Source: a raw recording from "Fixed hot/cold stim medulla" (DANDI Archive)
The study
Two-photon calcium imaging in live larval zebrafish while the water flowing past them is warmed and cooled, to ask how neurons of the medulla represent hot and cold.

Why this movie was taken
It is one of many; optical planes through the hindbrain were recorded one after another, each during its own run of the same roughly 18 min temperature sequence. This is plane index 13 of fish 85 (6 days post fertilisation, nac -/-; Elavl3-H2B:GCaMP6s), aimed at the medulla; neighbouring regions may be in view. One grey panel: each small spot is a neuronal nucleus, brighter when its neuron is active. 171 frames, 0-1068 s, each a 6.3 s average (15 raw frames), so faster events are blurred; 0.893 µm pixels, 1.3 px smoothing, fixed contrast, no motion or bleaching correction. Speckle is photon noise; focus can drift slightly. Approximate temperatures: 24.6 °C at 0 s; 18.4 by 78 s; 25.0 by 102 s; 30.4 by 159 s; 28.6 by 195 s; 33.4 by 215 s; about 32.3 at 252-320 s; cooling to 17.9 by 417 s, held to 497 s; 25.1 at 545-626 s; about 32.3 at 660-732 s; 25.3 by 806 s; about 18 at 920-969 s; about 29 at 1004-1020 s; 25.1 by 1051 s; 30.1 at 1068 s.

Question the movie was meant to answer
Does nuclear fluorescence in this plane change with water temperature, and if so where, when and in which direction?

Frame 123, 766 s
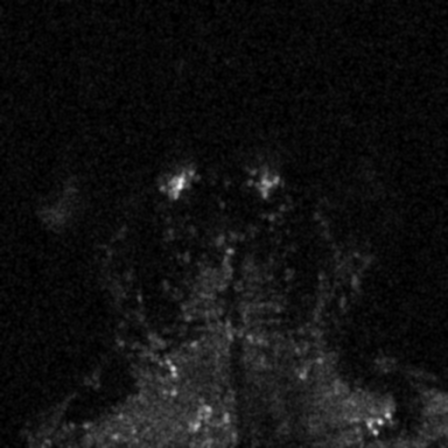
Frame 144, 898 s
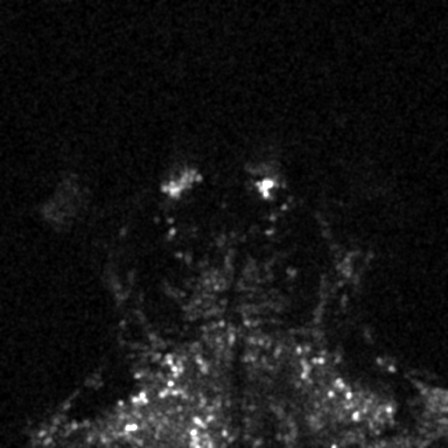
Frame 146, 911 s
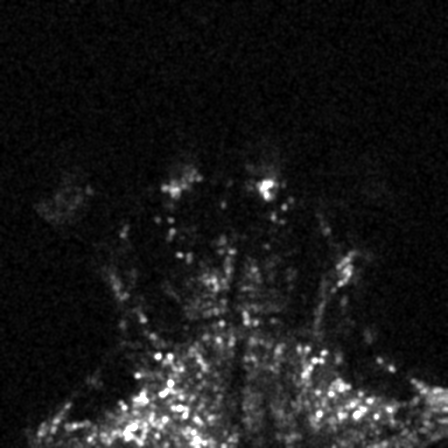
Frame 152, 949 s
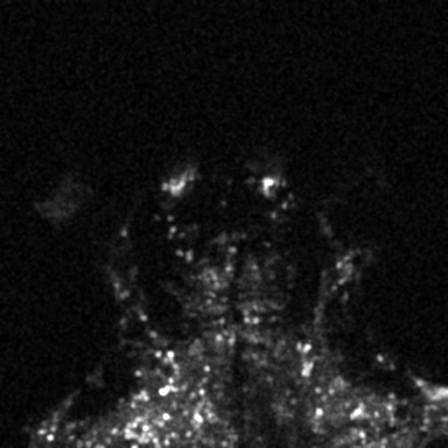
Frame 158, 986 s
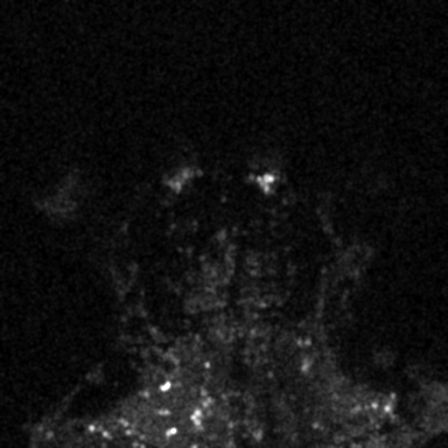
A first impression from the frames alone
Bilateral lateral groups are active at 25 °C after heat but silent at 25 °C after cold. Seen: a short chain on one side and a pair plus a single nucleus on the other brighten by 766 s, as water cools from 32 °C. They are almost the only bright cells at 823-854 s, mostly near 25 °C. At 547-578 s, also near 25 °C but reached from 18 °C, the same places are dark. The groups were bright in the cold holds and faded on rewarming. Inference: these cells may report temperature relative to recent history (an adapted set point) rather than absolute temperature or instantaneous rate, which would explain why neither sustained cold nor cooling alone fitted in the notes. Main alternative: the focal plane has its own thermal hysteresis, since tissue texture at 547 s differs from that at 854 s.

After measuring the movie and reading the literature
Hot-versus-cold comparison of brain cells confounded by focus
Seven fish hindbrain cells look brighter at 25 °C after heat than after cold, but the microscope viewed different depths and the water was still cooling in only one of the two periods, so the movie does not show that the cells remember past temperature.

The test this claim needs cannot be run: the same cells at the same depth, at steady 25 °C reached from heat and from cold. The two windows share no depth frames, and only the post-heat one was still cooling (25.3 to 24.2 °C, against flat 25.1 °C).

The contrast itself is visible. Seven of seven named nuclei are brighter at 806-866 s than at 560-622 s, six more than threefold. But 'silent after cold' is wrong for three of four left nuclei, which flare at 597 s in steady 25.1 °C water, and the seven do not share one time course.

The water ramps move the preparation sideways and apparently in depth. Tissue texture agrees at 0.93-0.95 within windows and 0.71 between them, and post-cold plane 13 looks more like post-heat plane 12 than like itself after heat. The inferred shift is 0.65 of a plane step.

The check requested on refiling changed my reading. Other frames at the post-cold depth show all four left nuclei bright at 108-140 s, around 24-25 °C after an earlier cold dip (76, 77, 166, 128 versus 40, 49, 31, 73; five versus nine frames). So focus does not hide the left cells, and coming from cold does not silence them. In that period water first drifted slowly down, but three or four remained bright at 144-150 s during warming, which counts against pure cooling sensitivity. Three of four were also bright after a 29 °C step at matched depth (two frames), which counts for history. For the three right nuclei, no clear matched-depth response was found, so focal loss remains likeliest there.

There is real cold- or cooling-linked activity: at the start, with depth nearly constant, signals climb within 25 s as water slips below 24.6 °C, with no preceding heat. Among depth-matched frames near the post-heat plane, six of seven cells are brighter when cooling than warming, but on only four warming frames from two ramps; 389,165 goes the other way.

Could the data handling have produced it? The single plane without axial correction can, for the right cells. The 6.3 s averaging and 1.3 px smoothing blur bursts and neighbours but cannot create differences lasting a minute; sampled stills did hide the 597 s flare. Fixed contrast clips bright cells but not the dim ones at issue.

I claim nothing beyond seven nuclei in one plane of one fish. No other movie tested them. Mouse lamina I neurons (PMC8374708) already combine cooling, end temperature and adaptation, and axial-motion artefacts are known (PMC7318612). Memory of past temperature is untested; 'artefact' here labels the hot-versus-cold comparison, not the cells' activity.

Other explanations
(1) Slow cooling/cold sensitivity without memory. For: activation at 0-31 s and (left cells) at 113-131 s during about -0.03 °C/s drift with no preceding heat hold; flat 25.1 °C is weaker. At depth 12.95-13.35 and 22-28.5 °C, 6 of 7 cells are brighter in cooling than warming frames (n=30 vs 4 frames, the latter from two ramps; 389,165 is opposite, 155 vs 181). Against: left cells stay bright at 144-150 s during warming (82, 118, 95, 135 at 144 s), and at 597 s in flat water; cold holds stay bright, so rate alone fails. About 0.45 overall.
(2) Adapted set point/recent history. For: left chain and 390,175 are bright (about 130-145) at 1036-1058 s after 29 °C at matched depth (n=2 frames, 12.52 vs 12.60, but cooling/warming then); the opening 24.6 °C at z 13.20 is mostly dark, although water at 24-25 °C after heat is bright. A brief earlier cold exposure need not fully adapt the cells, so 108-140 s does not refute it. Against: that same window is bright after cold, 0-31 s needs no heat, 389,165 stays dark at 1036-1058 s (36), and adding relative-cold terms raises in-sample R2 by at most 0.06. About 0.15.
(3) Focus alone for all seven. Against: the left-cell visibility above. About 0.1; for the right three alone about 0.6.
(4) Spontaneous or motor-linked firing of the left cells: fits 597 s and irregular bursts; behaviour is not available. About 0.25 for the left group.
(5) Absolute threshold near 25 °C: against, onset at 26-29 °C while cooling. Low.
These overlap and need not sum to one.

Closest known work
Nearest: PMC8374708 (opened, passages), mouse spinal lamina I neurons: cooling responses encode end temperature, decline when cold is held, and can adapt to baseline temperature. Same kind of tuning; different species and region, faster ramps, and no comparison of 25 °C reached from either side. PMC7318612 (opened, passages): micrometre axial shifts in two-photon imaging cause false intensity changes, corrected with a reference channel; same artefact class, but driven by mouse behaviour. PMC12151342 (opened, passages): larval zebrafish thermosensory mixed-selectivity neurons; these passages do not report this contrast. PMC13121368 (opened, passages): not thermal. What is left as new: nothing established; only an untested possibility of history-dependent cooling cells in the larval medulla.

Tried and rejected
WITHDRAWN: my first report called plane 13 after cold and plane 12 after heat 'matched depth'. They are not: 12.47-12.79 versus 12.05-12.24. Their similar counts of bright nuclei (40 vs 36) cannot test hysteresis. Also withdrawn: focal shift as the main cause for the left chain.
Split-half control in the medulla of plane 13: bright nuclei lost between halves of a window are 3/26, 1/29, 1/26 and 0/25, versus 7/32 and 9/25 between the post-cold and post-heat windows; turnover runs in both directions. The post-cold window also differs strongly from 108-136 s (9/32 and 19/41 present in only one). Counts in other movies: fish 73 12 vs 13, plane 6 26 vs 18, plane 12 13 vs 21; fish 76 1 vs 108 favours post-heat but has the lowest texture match (0.53) and up to -8.7 px shift, so it is uninterpretable, not negative. Regression was in-sample and collinear. The depth scale is derived from texture without a z-stack and may be affected by activity; two texture masks gave similar values.

